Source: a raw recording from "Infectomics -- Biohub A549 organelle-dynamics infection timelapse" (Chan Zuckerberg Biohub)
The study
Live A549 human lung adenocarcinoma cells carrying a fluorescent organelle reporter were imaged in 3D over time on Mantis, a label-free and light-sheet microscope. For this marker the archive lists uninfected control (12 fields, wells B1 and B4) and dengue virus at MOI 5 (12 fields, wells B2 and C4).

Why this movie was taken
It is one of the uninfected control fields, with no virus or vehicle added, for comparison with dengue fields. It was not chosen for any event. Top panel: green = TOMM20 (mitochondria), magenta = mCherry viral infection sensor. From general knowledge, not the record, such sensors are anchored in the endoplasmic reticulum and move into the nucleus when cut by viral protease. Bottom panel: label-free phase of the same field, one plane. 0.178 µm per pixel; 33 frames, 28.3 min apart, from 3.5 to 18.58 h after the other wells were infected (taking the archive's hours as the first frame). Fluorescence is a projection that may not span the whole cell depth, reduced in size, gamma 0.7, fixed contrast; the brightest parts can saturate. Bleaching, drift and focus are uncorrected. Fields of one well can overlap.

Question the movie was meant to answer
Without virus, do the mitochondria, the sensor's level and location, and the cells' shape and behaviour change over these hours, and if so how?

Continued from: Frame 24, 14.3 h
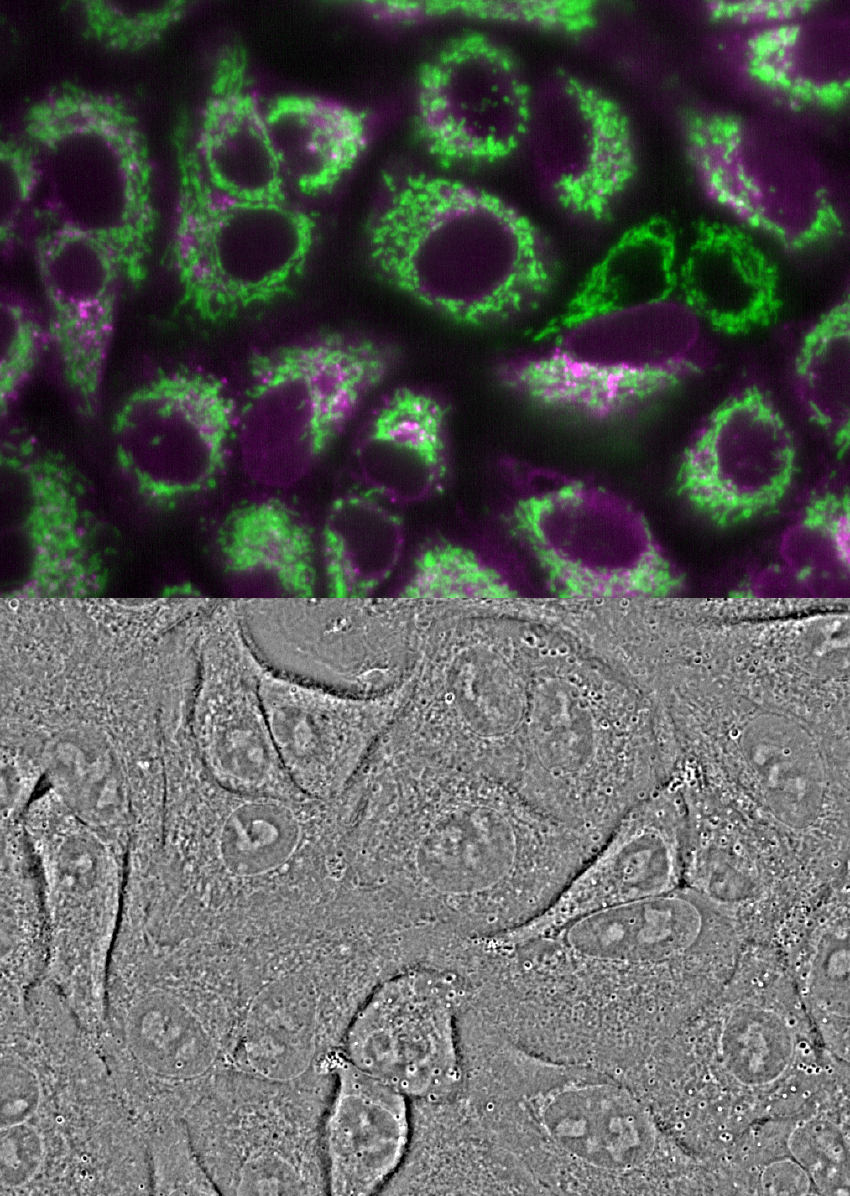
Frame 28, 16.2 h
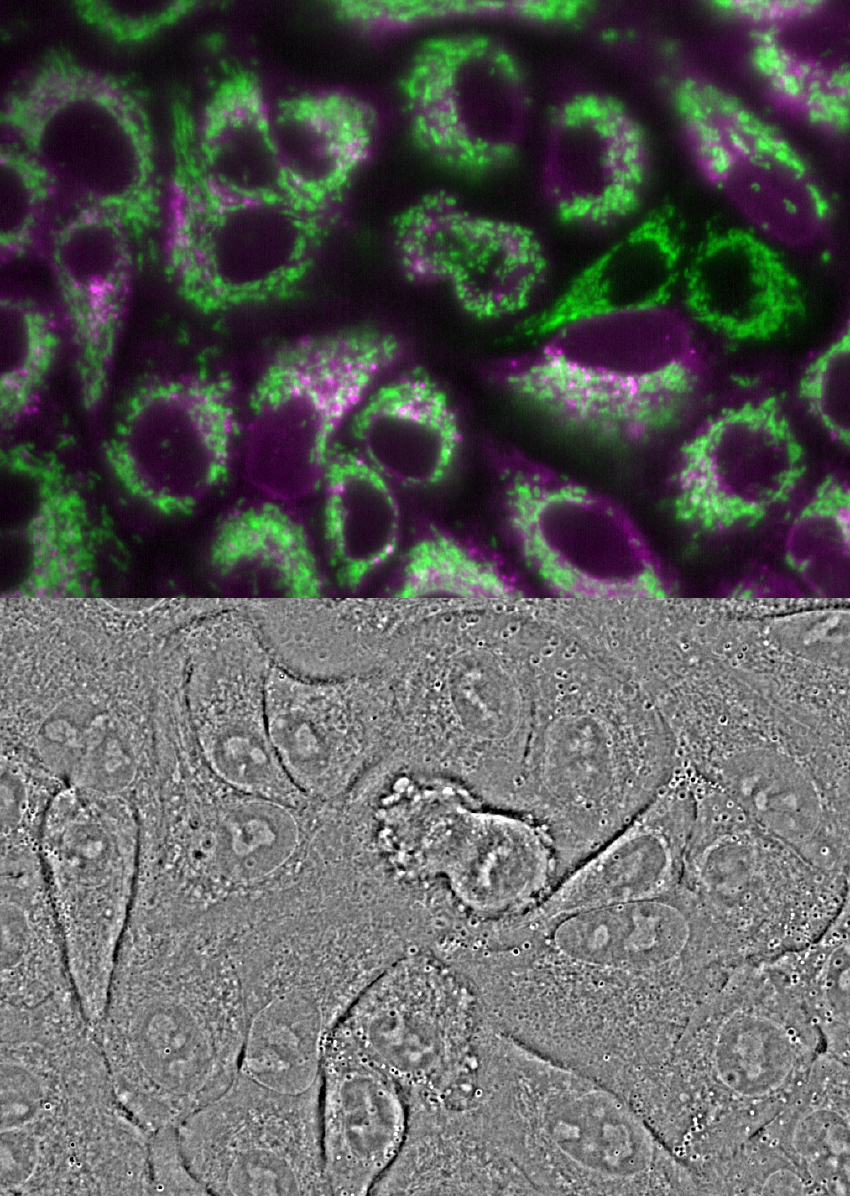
The central ring-networked cell has entered mitosis and is now dividing, the first clear division in view for several hours. At 15.3 h it is still spread around an intact mitochondrial ring, but its nucleoli have faded, perhaps in prophase; it is a thick-edged ovoid with radiating retraction fibres by 15.8 h, and deeply furrowed into two lobes by 16.2 h, so rounding and cleavage again take under an hour. TOMM20 breaks into granules that invade the nuclear space at 15.8 h, leaving cleared patches, probably where chromosomes or spindle exclude organelles. Both lobes receive granules and sensor puncta, and the inner lobe contains a dense bar, probably separated chromosomes. The outer lobe blebs, as the upper stacked cell did when it divided, so this is probably cortical pressure release during cytokinesis rather than apoptosis.

The low pair's upper daughter begins to extend roughly nine hours after cleavage: a pointed process reaches out at 14.8–15.8 h and gives way to a broad, ragged margin by 16.2 h. Its sensor cluster disperses and its mitochondrial cap opens into a ring; its sister stays compact. Above the dividing cell, one neighbour's ring becomes a crescent while the adjacent crescent opens, showing that these arrangements are reversible in interphase. Interior nuclei still show no sensor filling.

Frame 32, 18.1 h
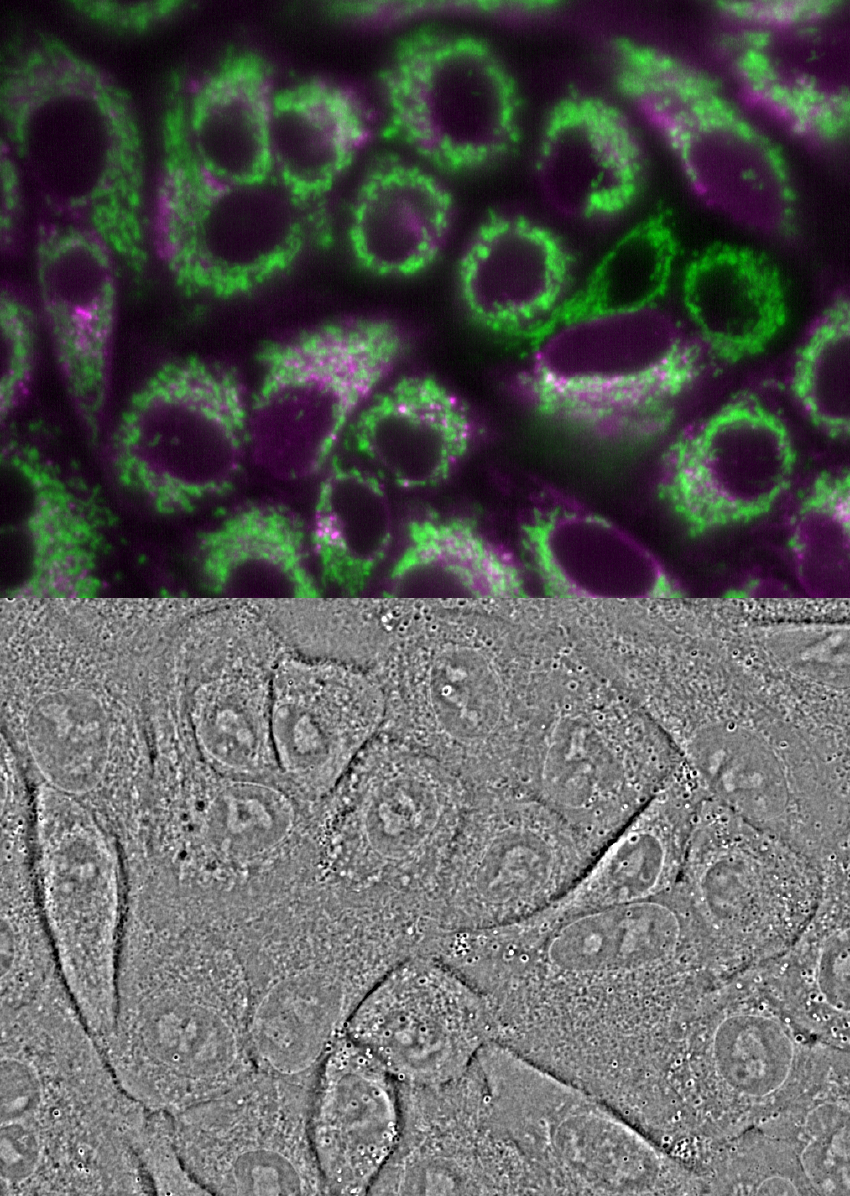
The central pair has completed division, and its two daughters respread at different rates. Separate mitochondrial rings are present by 16.7 h and the blebs are gone by 17.2 h, so they were part of cytokinesis, not apoptosis. The inner daughter is nearly flat with a clear nucleus at 17.2 h, about an hour after the furrow; the outer one also has a nucleus then, but keeps a thick edge until 17.6 h and is flat only by 18.1 h. The upper stacked pair spread in much the same one to two hours or slightly more, so it is the low pair that is unusual.

Sensor collects in both daughters at 16.7 h, then disperses. In the outer daughter a diffuse patch still overlies one side of the nuclear area at 18.1 h. It does not fill the nucleus evenly, so ER or other membrane above or below it is more likely than sensor cleavage.

The low pair's upper daughter draws its ragged margin in again by 18.1 h, so its spreading did not last. Its sister gathers sensor puncta beside its nucleus without dividing. Above the new daughters, the crescent closes into a ring, again in interphase. The sensor-poor pair stays sensor-poor.

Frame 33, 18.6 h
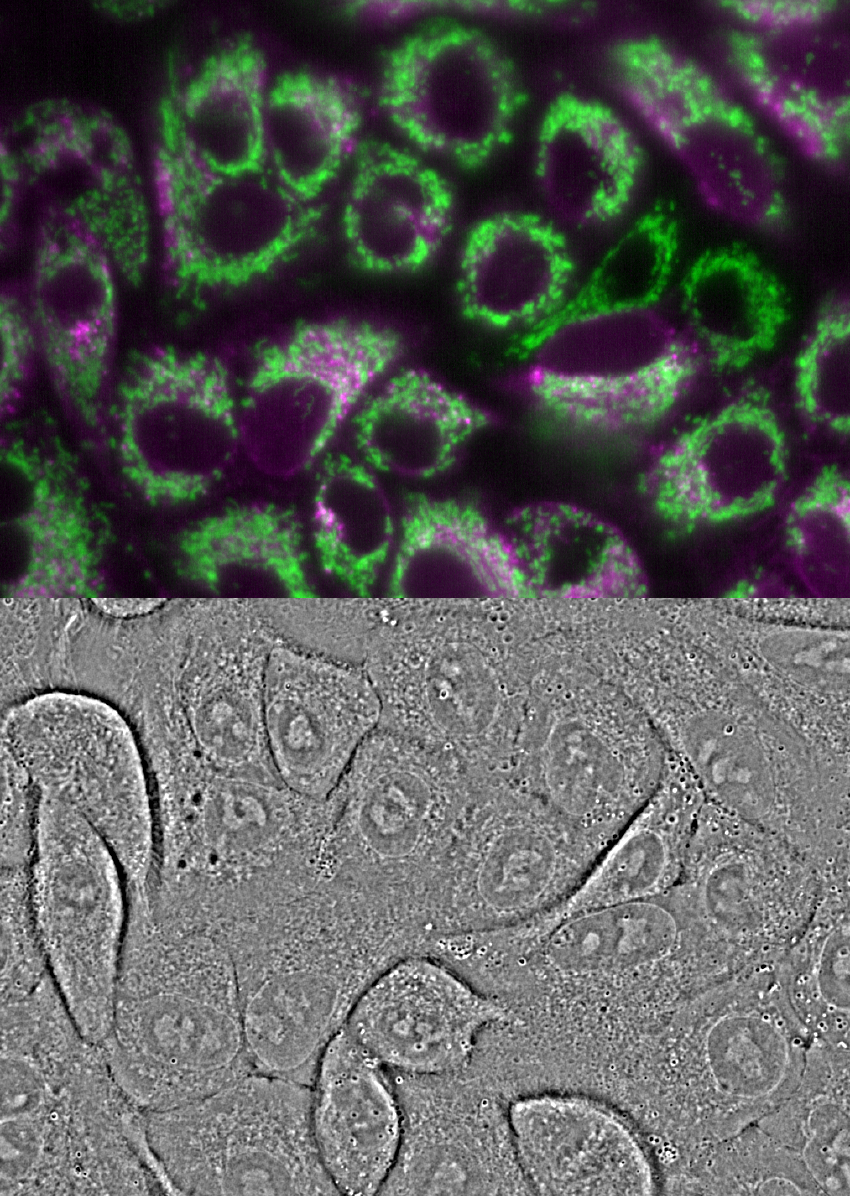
Two more cells have probably entered mitosis in the last interval: the large cell beside the spindle cell and the one at the lower edge near the low pair. At 18.1 h both were spread, with mitochondria around a clear nuclear space; now they are thick-edged domes without a visible nuclear outline. TOMM20 granules invade that space in both, leaving a dark patch in the lower cell, probably where chromosomes or spindle exclude organelles. Sensor spreads among the granules, as expected when nuclear breakdown mixes the compartments. A third thick-edged margin with fine fibres has appeared at the upper edge, perhaps another rounding cell mostly out of view. Cleavage is not reached before the movie ends, so division remains unconfirmed.

The low pair's upper daughter sends out a pointed margin again, with mitochondria following, so its spreading fluctuates. In the newest outer daughter, the sensor patch narrows at the nuclear edge, with a few mitochondria crossing there, supporting overlying membrane.

Overall, uninfected cells keep dividing and reshaping their mitochondria, and sensor clumps come and go without sustained bright filling of interior nuclei.

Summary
These A549 cells form a motile epithelial sheet in which each cell's mitochondria follow its cell cycle and shape. In interphase, TOMM20 outlines tubular networks that change between rings and crescents around intact nuclei, probably by microtubule transport. At mitosis, cells round and the networks become scattered granules or, in the sensor-poor cell, short tubules, as expected from Drp1-driven fission. Both daughters inherit mitochondria and rebuild networks around their new nuclei.

Three cells divided by 6.3 h. The sensor-poor cell divided by 8.2 h, and three cells partly out of view at the upper, far and lower edges probably divided between 7.7 and 8.7 h; another at the lower edge probably followed around 10.1 h. From about 11 to 15.3 h, the cells mainly spread, packed together and closed gaps. The central cell rounded at 15.8 h, was furrowed at 16.2 h and had become two flat daughters by 18.1 h. Two more cells, perhaps three, probably entered mitosis at 18.6 h, but their cleavage was not seen. Sensor puncta clustered beside nuclei and often dispersed, with and without division.

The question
The movie answers most of it. Mitochondria and cell shape do change without virus, through division (7.7 and 16.2 h), spreading and crowding (3.5 versus 11.0 and 18.6 h), and interphase repositioning. The sensor's distribution also changes: puncta gather and disperse, and sensor spreads among mitochondria, briefly entering the former nuclear space, in mitosis (8.2 h). In interphase its nuclear haze does not build up. In two expressing cells, nuclear signal above background ended 10–20% below its starting value (3.5–15.3 h and 3.5–18.6 h), while the sensor-poor lineage's nuclei stayed near zero. So the haze is sensor-dependent and steady. In a dengue field from the same dataset, areas of bright, mitochondria-free sensor, mostly nuclei, grow from under 1% of the field to about 19%; here they never exceed about 1.4%.

Perinuclear sensor level in those two cells also shows no clear trend. Slow drift below about a quarter cannot be judged, because bleaching and focus are uncorrected and background drops in one step after 11.5 h, here and in other fields. One field gives no division rate, and phase shows no clear cell death.

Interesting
1. Daughters respread at very different rates. Most daughters in view, including the central and upper stacked pairs, were flat within about one to two and a half hours, with sisters differing by about an hour, while the low pair stayed compact or fluctuated for over twelve. Crowding or weak adhesion could explain this. The difference is clear, the cause a guess; varying density on micropatterns while imaging paxillin and actin would test it.

2. Mitochondrial asymmetry can be long-lasting or reversible. The sensor-rich cell below the sensor-poor pair has its crescent at 3.5 h, lets tubules stray over the nucleus around 7.7–9.2 h, then keeps the same side to 18.6 h, while neighbours alternate with rings. Centrosome position or compression by neighbours may set this. I am confident in the pattern, less in the cause; centrosome labelling and brief nocodazole treatment would help.

3. Sensor clusters recur beside nuclei and look persistent in the spindle-shaped cell (11.0, 16.2 and 18.6 h). A control field of cells lacking the sensor shows no such puncta, so they are not autofluorescence or TOMM20 signal leaking through. They may be lysosomes holding mCherry, which can be cut free of its fusion partner there (PMC3931630), or ER-derived membrane. LAMP1, ER and centrosome markers, plus a non-cleavable sensor, would distinguish these.

